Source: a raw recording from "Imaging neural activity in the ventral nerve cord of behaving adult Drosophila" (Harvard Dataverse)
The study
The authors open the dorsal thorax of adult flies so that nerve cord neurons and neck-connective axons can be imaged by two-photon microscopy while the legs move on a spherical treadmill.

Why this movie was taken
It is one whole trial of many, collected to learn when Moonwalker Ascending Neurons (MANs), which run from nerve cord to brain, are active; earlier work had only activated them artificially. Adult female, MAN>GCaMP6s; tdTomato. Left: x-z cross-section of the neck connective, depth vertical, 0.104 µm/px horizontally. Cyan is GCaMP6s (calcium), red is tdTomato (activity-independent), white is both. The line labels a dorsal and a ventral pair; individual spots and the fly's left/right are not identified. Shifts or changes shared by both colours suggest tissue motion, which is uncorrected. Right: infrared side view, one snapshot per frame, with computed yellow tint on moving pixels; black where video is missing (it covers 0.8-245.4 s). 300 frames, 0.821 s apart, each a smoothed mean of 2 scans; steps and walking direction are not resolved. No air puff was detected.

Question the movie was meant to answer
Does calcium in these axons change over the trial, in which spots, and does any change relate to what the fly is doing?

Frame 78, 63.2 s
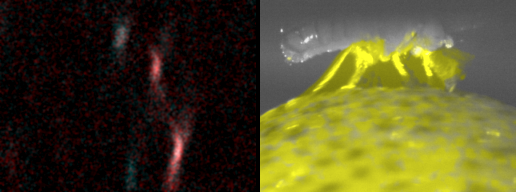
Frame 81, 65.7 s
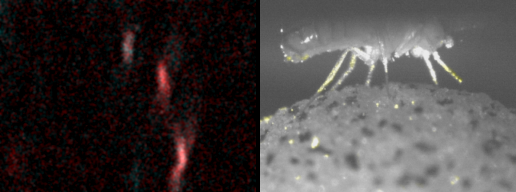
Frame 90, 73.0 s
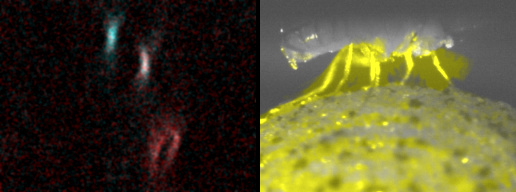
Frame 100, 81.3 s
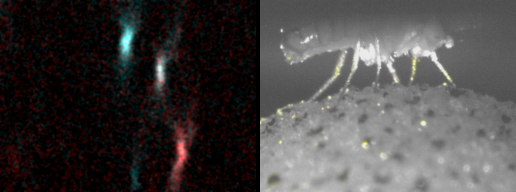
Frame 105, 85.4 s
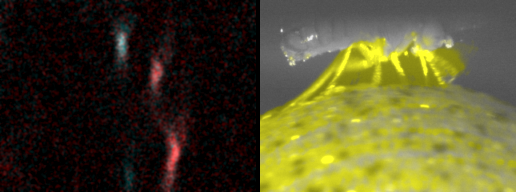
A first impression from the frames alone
Two kinds of signal in one line: the lower structure climbs with walking while the pair is flat or falling. Seen: the lower structure gains GCaMP6s gradually in most bouts, including 50-55, 121.5-124.7, 151.0-155.1 and 229.8-233.1 s, when the pair does not rise. It often gains little in the pair's largest bursts (73.0, 88.6, 97.7-99.3, 142.0 s). Because each can rise without the other, a single drive with two thresholds does not explain it. Inference: one MAN pair sends a walking-state signal and the other an action-related event signal. The driver's two pairs make this plausible, but the spots are not identified.

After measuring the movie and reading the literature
A lower moonwalker-line axon departs from the upper pair
In this one fly, a lower labelled structure (probably ventral moonwalker axons) brightened at 12 of 15 walking starts, 5 of them without the two upper axons, but in the one other fly where walking starts could be compared this pattern was absent.

The line in this movie labels a dorsal and a ventral pair of moonwalker ascending neurons. The source paper analysed only the dorsal pair, which is synchronous (r=0.96) and active when the fly pushes on the ball. The first reader proposed that the lower structure carries a separate walking signal.

Evidence against a general rule comes first. In fly 4, the one other movie with clear lower axons and enough walking starts, neither lower spot rose without the pair at any of 12 onsets, and the upper pair responded more often (10, against 7 and 5). Identity cannot be tested without tracing, and walking direction and pushing are not resolved.

In this fly the dissociation holds. The upper profiles correlate at 0.96 with each other but at 0.47-0.52 with the lower structure. A monotone function of the pair explains 31% of the lower signal, against 95% for middle from patch. In all four named bouts the lower ratio at least doubles while the pair is flat or falling. With equal thresholds, lower rises at 12 of 15 walking onsets and the pair at 7; five rises are lower-only. Its relation to walking is 0.60, and 0.49 after removing pair activity, image shift, registration quality and its own red; it is positive in both halves of the movie. Frame averaging, smoothing and display clipping can mix or distort signals, but do not predict opposite changes at steady red. A per-frame red mask gives the same trace (r=0.996).

The reverse dissociation is thin. Lower gains in 12 of 16 pair events, and only one, at 206 s, is a clean pair rise while lower falls. The pair also follows walking (0.45), and some walking leaves lower flat. So this is a bias, not a division into state and event channels.

Loose coupling does repeat: lower spots in flies 3 and 4 follow their tight upper pairs at only 0.39-0.52. In fly 4 one lower spot follows walking beyond the pair (0.52) and the other does not significantly (0.25, p=0.16). They correlate with each other at only 0.17-0.19, which argues against one shared walking-state signal and leaves side-specific activity or turning open. Fly 3 walks almost continuously; fly 1 lacks clear lower axons.

The nearest work is the source paper, with a later survey, PMC10076225, reporting that most ascending neurons encode walking and that MANs encode pushing, backward and, more weakly, forward walking. What remains new in the passages I read is ventral-pair activity distinct from the dorsal pair. That ventral MANs produce it is inferred from layout; its behavioural meaning is untested.

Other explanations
1. Tissue motion, focus or display processing. For: jumps at onsets; lower red brightens about 1.4-fold near 207-214 s without GCaMP gain; means of 2 scans give double images; about 34% of lower-ROI green pixels are black-clipped in a resting frame; over 1% of ROI pixels saturate in 6 green and 17 red frames. Averaging and smoothing would mix structures or blur them, and clipping would distort amplitude; neither predicts opposite changes at steady red. Lower-walking relation is 0.59 given shift and registration quality. About 5%.

2. One drive, different sensitivity. For: 0 of 15 onsets are pair-only, and only 1 of 16 pair events is cleanly lower-free. Against: that 206 s event; 5 lower-only onsets; isotonic R2 0.31; pair lags explain 28%. About 10%.

3. Lower structure is another labelled axon, not a MAN. Not excluded; no tracing. Layout in flies 3 and 4 argues against. About 25%.

4. Lower follows turning, speed or one side's legs. For: independent lower spots in fly 4, inconsistent bouts. Ball-blur index gave no support (-0.26 given walking here; +0.09 and -0.12 in fly 4) but is unsigned, unvalidated. About 40%, not excluded.

5. Lower rises accompany pushing rather than walking: not resolvable at one snapshot per 0.82 s.

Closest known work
Nearest: PMC6197219 (opened, passages). Same line and data; synchronous dorsal pair with push events. Left as new: ventral activity, which it set aside.

PMC10076225 (opened, passages). Most ascending neurons encode walking, some turning; the MAN line shows pushing and backward walking and weaker forward walking. The passages read do not separate dorsal from ventral MANs; Extended Data Fig. 7a, which might, was not seen.

PMC9411199 (opened, passages): pan-neuronal connective imaging; no MAN result found.

PMC10168698, PMC7710706, PMC12222017: search results only, not opened.

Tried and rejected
Ball motion-blur index: first run failed on black frames; rerun uninformative, and fly 4's left-minus-right difference did not track it. First onset list double-counted adjacent frames, replaced by single onsets. Unequal thresholds for pair and lower replaced by equal ones. Null with a pre-chosen kernel replaced by one that includes kernel choice. Splitting the lower structure: parts covary at 0.80-0.98, no second signal resolved. Fly 1's faint lower spots: red itself follows walking, so unusable. Not run: tracing, single-pair drivers, treadmill velocities (not in the files).

